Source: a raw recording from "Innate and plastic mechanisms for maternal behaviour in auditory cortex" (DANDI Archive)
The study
Virgin female mice can learn to retrieve isolated pups, which emit ultrasonic distress calls, while co-housed with a mother and litter. The authors imaged calcium in excitatory or inhibitory neurons of female auditory cortex while playing pure tones, pup calls, or calls morphed in tempo, asking how much sensitivity to pup calls is innate and how experience and oxytocin shape it.

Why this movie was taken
It is one of many recordings collected to compare sound responses across cell types, experience and sounds; it was not chosen for what it shows. Mouse EV44 (C57BL/6), a pup-experienced, co-housed virgin, was imaged in vivo by two-photon microscopy in left auditory cortex. A calcium indicator (not named) in inhibitory neurons brightens as calcium rises with firing. Pure tones in half-octave steps were played; sound times are not stored, so changes cannot be matched to tones. Single grey panel; scale and depth not recorded. The clip is raw frames 917-1150 of 1450, about 3.9 frames per second, lasting 58.62 s from its own zero. A running mean of 5 frames (1.3 s) blurs fast changes; 1.1 px smoothing, fixed contrast, enlarged 1.5-fold. Motion and bleaching are uncorrected; fine flicker is photon noise. The view may be rotated or mirrored.

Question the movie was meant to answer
Do inhibitory neurons in this field change in brightness while tones are played, and if so which ones, when and for how long?

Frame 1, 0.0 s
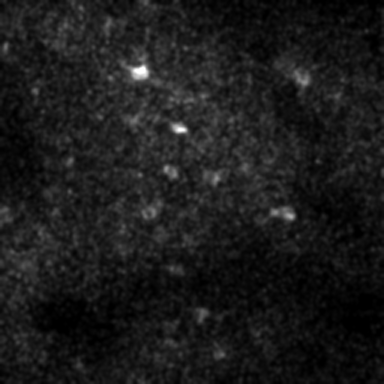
Inhibitory interneurons in the auditory cortex of this pup-experienced virgin female are being watched through their calcium. These cells are a sparse minority in cortex, scattered among unlabelled excitatory neurons, and they release GABA, which limits how strongly, how long and how selectively their neighbours answer sound. When thalamic and local excitatory input makes one spike, voltage-gated channels admit calcium and the indicator brightens within a fraction of a second; pumps and buffers then clear the calcium over roughly a second or more. Tones test which frequencies recruit which cells, the baseline against which pup-call responses can be judged.

About a dozen somata stand out from a dim haze, probably out-of-focus neurites and cells. Two are far brighter than the rest: a compact soma with a faint process, and a smaller elongated body nearby. Several dimmer cells, including a clear ring below them, have dark centres, as expected when indicator stays in cytoplasm and out of the nucleus, suggesting healthy cells. The darkest patches are probably vessels or tissue shadowed by them.

One frame cannot separate firing from high resting calcium, heavy indicator expression or better focus. The bright pair may be active or merely well labelled; only rises and decays will tell.

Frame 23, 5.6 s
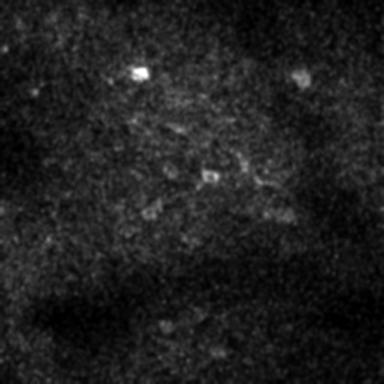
One interneuron in the middle of the field begins to fire late in this interval, most simply because synaptic input has just reached this patch of cortex. From about 5.1 s its cytoplasmic ring brightens by more than half, with its short process and a branched neurite that was faint by 4.6 s. The surrounding haze, probably labelled neurites and out-of-focus cells, rises about a fifth over the same half second. Calcium entering somata and dendrites during spiking would light all of these together, though the neurite may belong to another cell.

The ring was already visible by 3.8 s, keeps its outline and does not move sideways, so calcium fits better than a change of depth, although a small axial shift is not excluded. In other work, a few microns of such movement alters soma brightness relatively little [PMC7318612]. A tone may have started it, but sound times are missing.

The small elongated body dips, partly recovers by 2.3 s, then fades, and the elongated interneuron on the right dims slowly; falling calcium or slow drift could do either. The brightest soma stays steady, though saturation could hide changes.

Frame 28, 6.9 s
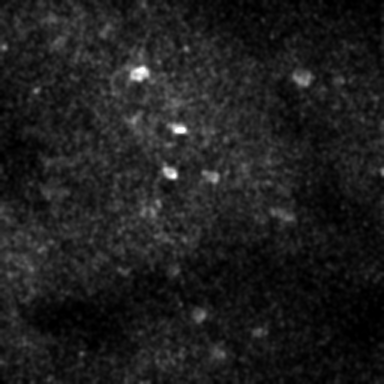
A brief burst of activity passes through this interneuron network, and the cells join it in sequence. The central interneuron roughly doubles its signal by 6.1 s and falls from about 6.4 s. The cell left of it starts later and peaks near 6.9 s at about two and a half times its starting brightness. The haze peaks at 6.1 s and is already falling, and the branched neurite fades with it. Calcium loading and clearance in cells and dendrites with different timing would give this order, perhaps because each receives its input at a different delay or keeps spiking for longer.

The central ring holds its outline as it rises and falls, neighbours such as the lower-left ring barely change, and nothing shifts sideways. This supports the earlier reading that the central cell had begun to fire. The small elongated body and the nearer soma beyond the dark band also rise, so several interneurons are probably recruited together.

The 1.3 s averaging stretches each change, and a small depth shift could add to some of them. A tone is a plausible trigger, but its time is unknown.

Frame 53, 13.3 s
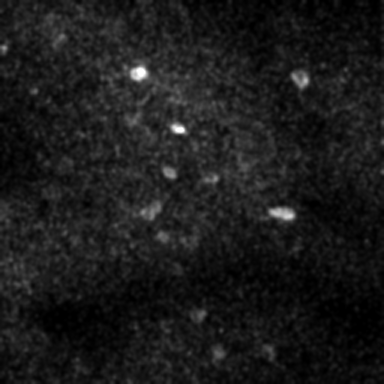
A second, smaller burst crosses the network about five seconds after the first, again recruiting interneurons in sequence. The haze rises from 10.2 s and peaks near 11.5 s. The left cell more than doubles between 10.8 and 12.0 s, then loses most of the gain by 13.3 s, as it did after 6.9 s. Its position and outline hold, so spiking followed by calcium clearance is the simplest account. The small elongated body and a soma below the lower-left cell rise over the same second.

The elongated interneuron on the right answers later, nearly doubling from 11.3 to 13.0 s. The central cell, which doubled in the first burst, brightens only slightly near 10.8 s. Different cells and a different balance between bursts suit different inputs, for example tones of different frequency, better than the brain repeating one movement.

The left cell, small body and nearby somata tend to rise and fall together, which could be shared drive or a little common depth change. The five-second spacing hints at a stimulus rhythm, but two bursts cannot establish one.

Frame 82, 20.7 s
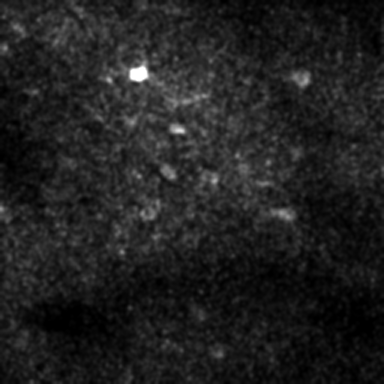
The network shows two more haze rises at the same spacing, a weak one from about 15.4 s and a strong one that has just begun at 20.2 s. Both fall about five seconds apart in line with the earlier bursts, so a regular drive such as the tone sequence is becoming more likely, although no sound time confirms it.

Between them, the small elongated body more than doubles from 15.4 s and stays high from about 17.5 to 19.5 s. The right-hand elongated interneuron rises twice, near 17 and 18.8 s, and the left cell rises more modestly. All three decline before or during the new burst. Repeated spiking could hold calcium up for that long, and a pause in firing or inhibition from other interneurons could end it. Because they move partly together, slight depth change may contribute, but the tissue does not shift sideways and the other profiles persist.

The brightest soma joins the strong burst: it stays level until 20.2 s, then brightens abruptly by 20.7 s as a neurite beside it stands out. Calcium entry into soma and dendrite fits; saturation hides the size of the rise.

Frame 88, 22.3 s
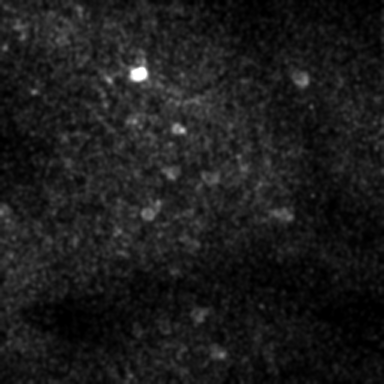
The brightest interneuron and the fine neurites around it gain and then lose signal within a strong network burst, as expected if spiking loaded soma and dendrites with calcium that was then cleared. The haze across the tissue peaks near 21.2 s and is back close to its resting level by 22.3 s. The soma grows larger and saturated, and a faint process links it to the curved neurite on its right, so that neurite probably belongs to this cell. Thin oblique neurites below left and a bright spot beside the soma stand out from about 21.0 to 21.8 s, then fade with the haze. These neurites have no visible link to the soma, and other interneurons probably supply some of them.

The tissue does not shift sideways and most somata stay recognisable. However, the small elongated body and the right-hand interneuron dim while the others brighten. Inhibition could have silenced them as their calcium cleared, since interneurons also inhibit one another, but a brief depth shift could do the same. Some contribution from movement therefore remains possible, and a sound-triggered twitch would keep the same rhythm as a sound response.

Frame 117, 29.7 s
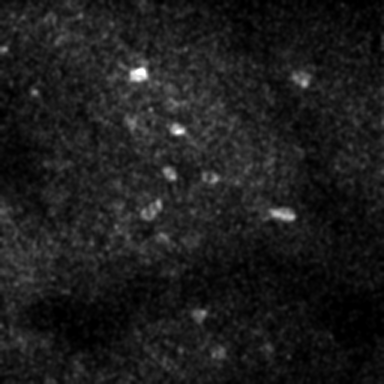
Individual interneurons fire at different times here, so this looks more like scattered activity than the whole plane settling at a new depth. The left cell gives the clearest transient: it more than doubles from 24.1 to 25.3 s, as the haze rises briefly, then loses nearly half of that gain by 26.1 s. This rise falls off the roughly five-second spacing, so it may be spontaneous or driven by something other than the tones.

The nearer soma beyond the dark band brightens next, by nearly two-thirds from 25.9 to 26.9 s, and decays over the following second and a half. The small elongated body rises with each of these, peaking near 25.1 and 27.6 s. The right-hand elongated interneuron climbs by 25.3 s, eases back, and climbs further to 27.9 s, staying raised to 29.7 s as if it fired repeatedly. These staggered peaks at fixed positions fit calcium in separate cells better than one shared movement, although slow drift may add to the right-hand cell's long rise.

The brightest soma settles from its burst by about 25.3 s, showing internal texture again, as clearing calcium would allow.

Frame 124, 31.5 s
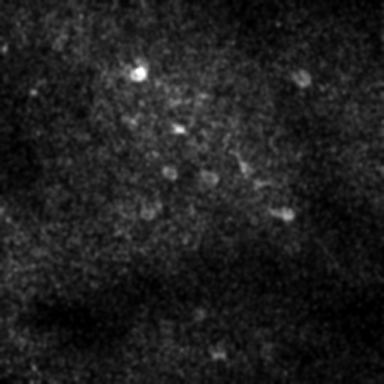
Another network burst begins, this time seen more in neurites than in cell bodies. The haze rises from about 30.7 s, close to the earlier five-second spacing. Between 30.2 and 31.0 s a neurite with a thickened branch point and a second short process emerge to the right of the central cell, and they hold to 31.5 s. A neurite of the same form lit there around 5.6 s, so this is probably the same dendrite loading calcium again. The central cell barely brightens with it now, which weakens any claim that the dendrite is its own; another interneuron out of plane may own it.

Several somata move the other way. The small elongated body, the left cell, the right-hand interneuron and the nearer soma beyond the dark band lose signal from about 30 s. Clearance after earlier firing, or inhibition, could explain this. A small depth shift might also, because the upper lobe of the lower-left profile fades and the upper-right cell looks more ring-like. Nothing shifts sideways, however, and the overall picture stays the same.

The brightest soma stays saturated, so its activity remains unreadable.

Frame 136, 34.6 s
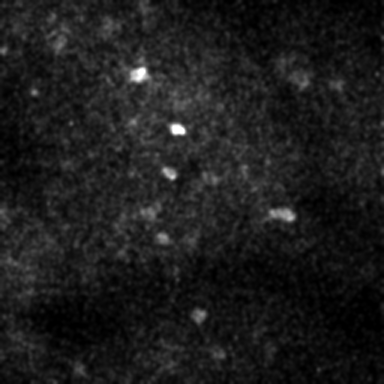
As the burst of haze and branched neurite fades by 32.5 to 33.0 s, a different set of interneurons becomes active together. The small elongated body, the left cell and the nearer soma beyond the dark band all peak near 33.5 to 33.8 s, and the soma below the lower-left cell peaks about a second later. Two of them roughly double. Shared excitatory input, such as a delayed or offset response to sound, could recruit them as a group, and the left cell and small body rose together around 12 s too. Firing that outlasts the haze by a second or more also suits interneurons that spike repeatedly.

The left cell closes from a faint ring into a compact oval as it brightens. Cytoplasmic calcium alone should not fill the nucleus, so blur from a bright cytoplasmic rim, or a slightly different cut, probably helps. It then dims by about a fifth to 34.6 s, as clearing calcium would, while the small body stays near its peak and saturated.

The central cell returns to its usual faint ring. The tissue does not shift sideways, so depth change is a possible contributor rather than the main explanation.

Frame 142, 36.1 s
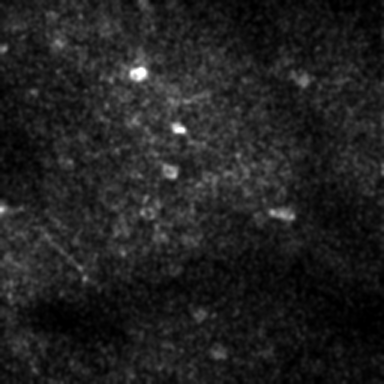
A strong network burst begins near the end of this interval, again close to the five-second spacing. Little changes until about 35.6 s; then the haze rises by more than a tenth to 36.1 s, and fine neurites emerge with it. A long oblique neurite appears at lower left, and a short one between the brightest soma and the small body. An interneuron at the left edge, with a process, brightens by nearly half in the last quarter second, which is fast enough for calcium entering during spiking.

Other cells behave differently. The small elongated body and the somata below the lower-left cell and beyond the dark band lose signal, as if the group that peaked before 35 s is clearing its calcium. The left cell keeps its brightness while a dark centre opens in its compact oval. Calcium loss alone would not open a nucleus in a cell that has not dimmed, so a slight change of cut is likely there.

Calcium therefore explains most of the brightening, with some depth change probably added. The brightest soma looks fuller as neurites appear, as in the burst near 21 s; it may be firing with them.

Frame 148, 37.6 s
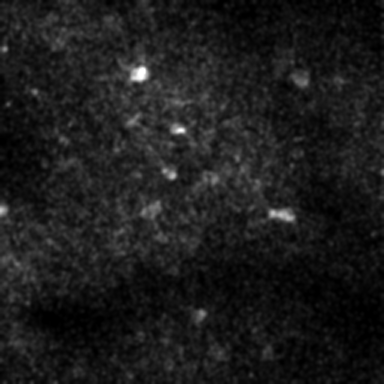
The burst peaks and dies away within about a second, as a brief network volley and its calcium clearance would. The haze is highest from 36.6 to 36.9 s and nearly back to its earlier level by 37.6 s. The left-edge interneuron reaches more than twice its starting signal near 36.9 s and loses over half of that gain by 37.6 s, in place, making it a clear candidate for firing. The long oblique neurite lasts to about 36.9 s and is gone by 37.6 s, so it was probably a dendrite or axon lit by the same volley; its parent soma is not visible.

The brightest soma fills out and then recedes with the haze, though saturation hides its size. The right-hand elongated interneuron does the reverse, dipping near 36.6 to 36.9 s and recovering by a third at 37.6 s. Inhibition during the volley followed by renewed firing would give this order.

The left cell shrinks from a ring to a small two-lobed remnant with a faint oblique process. Calcium alone would not remodel it so much, so a small depth change probably overlaps the burst. The field does not shift sideways.

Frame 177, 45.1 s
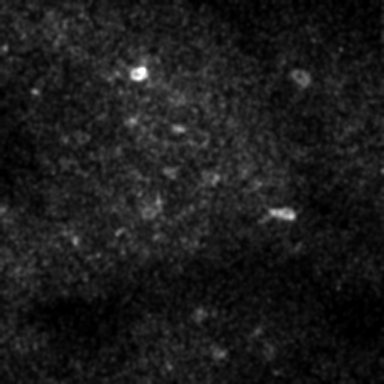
The network is quieter here, with no strong burst in the haze, but single interneurons still rise and fall. The right-hand elongated cell climbs by more than a quarter to a peak near 39.2 s and eases back over several seconds. It dips at 43.0 s and rises again by nearly half to 44.3 s before declining, as repeated bouts of firing would do.

The small elongated body and the left cell dip together near 40.7 s, rise together to about 42.0 s and fall together over the next second. The small body gains about half and the left cell about a third. Their shared timing repeats earlier intervals and suggests common input, though a small common depth change could contribute. Both then decline slowly to faint remnants by 45.1 s, too slow for one decay alone, so falling activity or slight drift may be involved.

The brightest soma now shows a dark centre inside a bright rim, probably its nucleus free of indicator, which suits a healthy cell. Lower calcium could have unmasked it by reducing saturation. The tissue keeps its position, and weak haze around the expected tone spacing means not every bout of input recruits this field.

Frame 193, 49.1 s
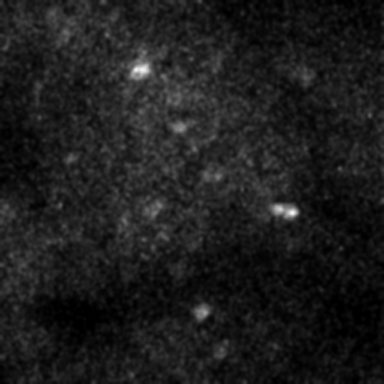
The tissue makes a real shift late in this interval, the first in this clip. Between 48.4 and 49.1 s the brightest soma, the right-hand elongated cell and the soma beyond the dark band all move the same small distance in the same direction, which calcium cannot do. The left cell vanishes at the same time, the upper-right ring fades to a smudge, and the right-hand cell splits into two lobes, so depth changed too. The brightest soma's fall at 49.1 s therefore cannot be read as calcium clearance. A posture change or movement by the animal is a likely source, but nothing here records it.

Before that jump the plane was steady, so brightness is easier to read. The nearer soma beyond the dark band climbs from about 46.3 s and is some 80 per cent brighter by 48.4 s, in place, and the small elongated body rises by half from 46.8 s. Firing is the more likely cause of both, perhaps with the animal's arousal rising before it moved, though slow drift could add to ramps this long. No clear haze burst marks a stimulus here.

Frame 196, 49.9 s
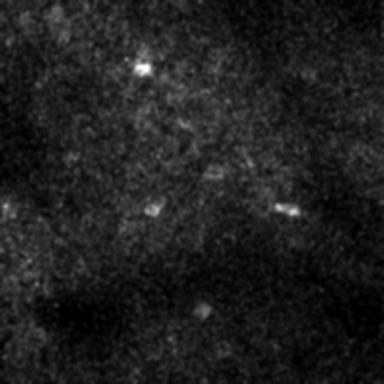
The interneurons are still being carried through the imaging plane, completing the shift seen just before 49.1 s. The brightest soma, the right-hand elongated cell and the nearer soma beyond the dark band creep a little further in the same direction. As they do, the small elongated body shrinks to a thin streak, both somata beyond the dark band fade, and the upper-right cell nearly disappears. These losses belong to a new cut through the tissue and say nothing about firing.

Two interneurons gain signal. The lower-left soma brightens by about half from 49.1 s and resolves into a small ring, as calcium in its cytoplasm or a cut through its nucleus would show. The left-edge interneuron, which fired near 36.9 s, brightens by over 40 per cent at the same time, and the haze begins to rise. Three structures starting together suit a new bout of network activity, but the tissue is still moving, so refocusing cannot be set aside yet.

The central cell regains a faint hollow outline as a short oblique neurite sharpens to its right. The brightest soma becomes more compact as its movement slows.

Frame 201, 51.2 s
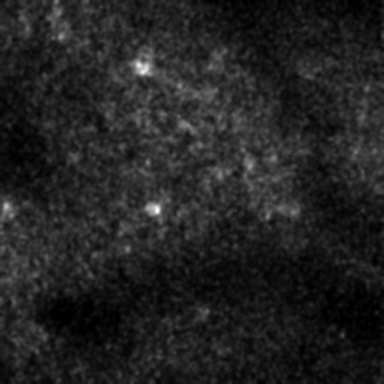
With the sideways shift now finished, two interneurons light up together in the new plane, probably because they fire. The lower-left soma gains nearly half again to a peak near 50.7 s, about twice its level before the shift, and stays high to 51.2 s. The left-edge interneuron peaks at the same moment, at roughly twice its pre-shift level. The haze rises by about a tenth with them, as input reaching many neurites would produce. Spiking fits this shared timing in two separate cells better than two lucky cuts, although depth may still be settling. The lower-left ring fills as it brightens, brightest on one side; blur from a bright rim or a cut leaving the nucleus could hide the dark centre.

Other cells are being lost. The right-hand elongated interneuron's two lobes fade steadily from 49.9 to 51.2 s until little stands above the haze, and the soma beyond the dark band shrinks away. Their outlines go as well as their signal, so loss from the plane is more likely than calcium clearance. The central cell breaks into patches, and by 51.2 s the brightest soma dims and turns patchy.

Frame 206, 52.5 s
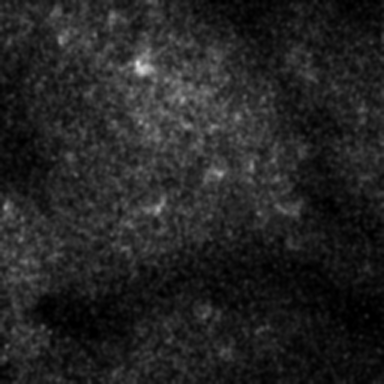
The two interneurons that lit together now decline together, as clearing calcium would make them. The lower-left soma loses most of its gain between 51.2 and 52.5 s, and the left-edge interneuron falls by about a quarter. Their shared rise and fall, at fixed positions far apart, strengthens the case that both had fired. As it dims, the lower-left profile gives way to a thin oblique streak, probably the cell's edge and an emerging process, so a small change of cut may overlap with the clearance.

The haze stays high, brightest below the brightest soma. Continued activity in many fine neurites could hold it there, but out-of-focus labelled tissue in the new plane could too.

The central cell regains an arched, one-sided profile from about 52.0 s while the spot on the neighbouring neurite narrows and fades. The nearer soma beyond the dark band shows a faint ring, and the right-hand cell a thin curved edge. These fit fresh cuts through the same cells. The brightest soma is dimmer than before the shift and only changes outline, filling and then becoming hooked.

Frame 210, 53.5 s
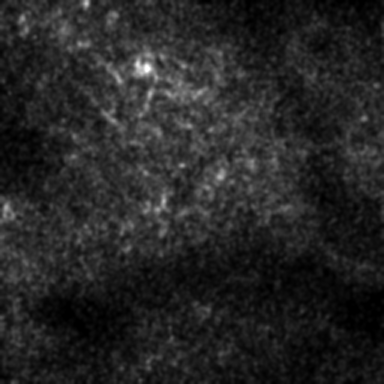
Fine interneuron neurites light up around the brightest soma, probably because a new volley of activity loads dendrites with calcium. From 53.0 s thin strands sharpen out of the haze: two oblique neurites left of the soma, a kinked process running from its lower edge, probably its own dendrite, and a mesh to its right. All strengthen together to 53.5 s while the haze rises slightly. Once the tissue's displacement is allowed for, the oblique neurites lie where similar ones lit near 21 s, so the same dendrites are probably active again. The brightest soma gains about a fifth over the same second, and the left-edge interneuron begins to rise at 53.5 s.

Nothing shifts sideways here, but depth may still move a little. The central cell's arch shrinks to a spot, the right-hand cell's edge dissolves, and small bodies emerge at upper left, changes that calcium alone would not produce. Activity and a slightly different cut therefore probably overlap, and the volley cannot be tied to a tone.

The brightest soma splits into two lobes around a dark notch, possibly an edge of its nucleus.

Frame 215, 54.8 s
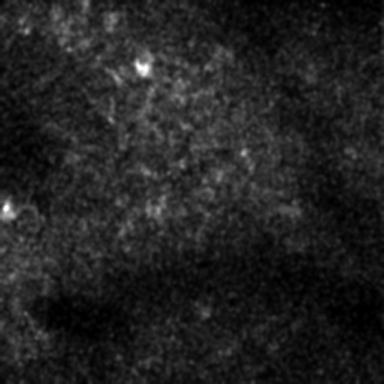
The volley in the fine neurites ends while the left-edge interneuron keeps firing, or at least keeps its calcium high. The strands around the brightest soma hold or sharpen until about 54.0 s, when the haze peaks, then fade together. By 54.8 s the mesh to its right has dissolved and the kinked process is only a trace. Dendritic calcium can clear this fast, and many cells driven by one input would fade together, so fibres without a visible link to that soma need not mean the plane has moved.

The left-edge interneuron rises with the volley, gaining about three-quarters from 53.5 s to its peak near 54.5 s, and remains saturated as the neurites fade. It had also brightened near 36.9 and 50.7 s, so this is a third bout in the same cell. A thin hollow ring, probably a neighbouring soma, emerges beside it from 53.8 s, so some change of cut could contribute.

The brightest soma's two lobes merge into a bright cup beneath a dimmer rim with a dark centre. This supports reading the earlier notch as the nucleus's edge, with indicator concentrated in cytoplasm on one side.

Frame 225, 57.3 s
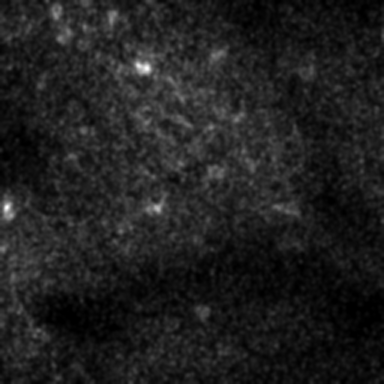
The left-edge interneuron holds its high signal for about two seconds, which one brief spike burst would not do, and then starts to fall. It stays near its peak and saturated until about 56.6 s and has lost over a tenth by 57.3 s. Sustained or repeated firing fits a plateau followed by decay, though saturation flattens the top and a held focus could mimic it.

The lower-left soma rises by about a third to 56.6 s, its second gain since the tissue shifted, and eases back slightly by 57.3 s. It is a compact bright body with a process attached, supporting the earlier view that its streak was a process. Firing is again plausible; the central and upper-right cells regain form around then, so refocusing may add to it.

The neurites left of the brightest soma fade by 55.3 s, as does the hollow ring at the left edge. A row of small beads, possibly an axon with varicosities, shows until 55.5 s; the bright spot at its end lasts to 56.8 s. Separate oblique strands then emerge below and right of the brightest soma, whose cup flattens into two lobes and dims.

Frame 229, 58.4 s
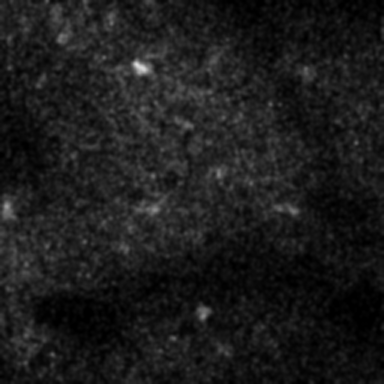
The left-edge interneuron completes its decline, giving a full rise, plateau and fall. It dims steadily from about 56.8 s and by 58.4 s has lost most of the gain it made after 53.5 s. Calcium clearance after sustained firing would do this. The fall is not specific to one cell, however: the haze drops by about an eighth, the lower-left soma flattens into a streak, the strands right of the brightest soma dissolve and that soma dims to an oblique wedge. The end of a shared bout of activity fits these falls, but the reshaped profiles mean some loss of focus is likely too.

The nearer soma beyond the dark band goes the other way, brightening by about a third and becoming compact. The right-hand cell's thin edge thickens at one end. New firing or a new cut could explain either.

Across the clip, interneurons do show rises and decays at fixed positions, most clearly while the tissue held still before 48 s. Many of the larger haze rises kept a spacing near five seconds, as regular tones might produce. Without sound times, a tone response remains likely rather than shown.

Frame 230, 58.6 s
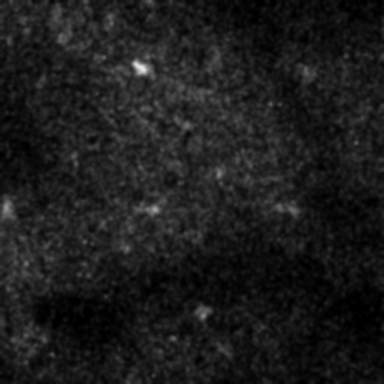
The interneurons show no clear change over this last quarter second. The brightest soma keeps its wedge-shaped profile, the left-edge cell stays a modest patch, and the compact soma beyond the dark band holds its signal. The right-hand cell looks slightly softer and the central cell's remnant a little smaller, but neither difference clearly exceeds the flicker.

This steadiness says little about firing, because the two frames share most of their 1.3 s average, so a brief calcium rise would be diluted. The left-edge cell's decline has not visibly continued, but the clip ends before showing whether it has settled at a resting level or whether the plane has simply paused. Its earlier fall therefore remains unresolved between calcium clearance and loss of focus, and no tone response can be assigned to any interneuron.

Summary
Inhibitory interneurons of auditory cortex release GABA onto neighbouring neurons, limiting the strength, duration and selectivity of sound responses. Spiking admits calcium, which brightens the indicator; pumps and buffers then clear it. Until about 48 s the tissue holds its sideways position and the overall picture stays similar, while individual interneurons rise and fall in place, so most changes are probably calcium. Short bursts of haze and fine neurites, about a second long, begin near 5.4, 10.5, 15.9, 20.7, 31.0 and 36.1 s, with another at 24.1 s. Different cells join different bursts. In the bursts near 21, 31 and 36 s some somata dim as others brighten, through inhibition, clearance or a small depth shift. Between 48.4 and about 50 s the tissue moves by roughly a third of a soma's width and its depth changes; it stays displaced. Several cells are lost, while the lower-left and left-edge interneurons light in the new plane and neurites near the brightest soma light again around 53.5 s.

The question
Partly answered. Interneurons do change brightness, usually for one to three seconds. The central cell doubles near 6.1 s. The left cell more than doubles near 6.9, 12.0 and 25.3 s. The right-hand elongated cell peaks near 13.0, 27.9 and 39.2 s, and the left-edge cell near 36.9 and 50.7 s, then from 54.3 to 56.8 s. The lower-left soma peaks near 50.7 s. Six of the seven largest haze rises before 48 s fit a spacing near 5.1 s, a match expected by chance about 4 per cent of the time. Another tone recording of this mouse shows similar spacing. This suggests sound-driven activity, but some expected times lack a clear burst, and a sound-triggered twitch could keep the same rhythm. Without sound times no change can be matched to a tone or frequency. Averaging and saturation hide true speeds and sizes.

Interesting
1. Bursts at the same spacing light different cells and neurites, as tones of different frequency might. I am moderately confident of the differing patterns, less of their cause. Recorded sound times, with repeats of each tone, would test it.

2. The left cell, the small elongated body, the nearer soma beyond the dark band and the soma below the lower-left cell often rise and fall together. Shared input or electrical coupling could do this, but so could a small common depth change. A calcium-insensitive second fluorophore or fast volumetric imaging would separate them.

3. The displacement near 49 s lasts to the end, and is followed by a high haze and joint activity of two interneurons. Arousal with a posture change is possible; I am confident of the displacement, not its source. Synchronised body and pupil video would help.

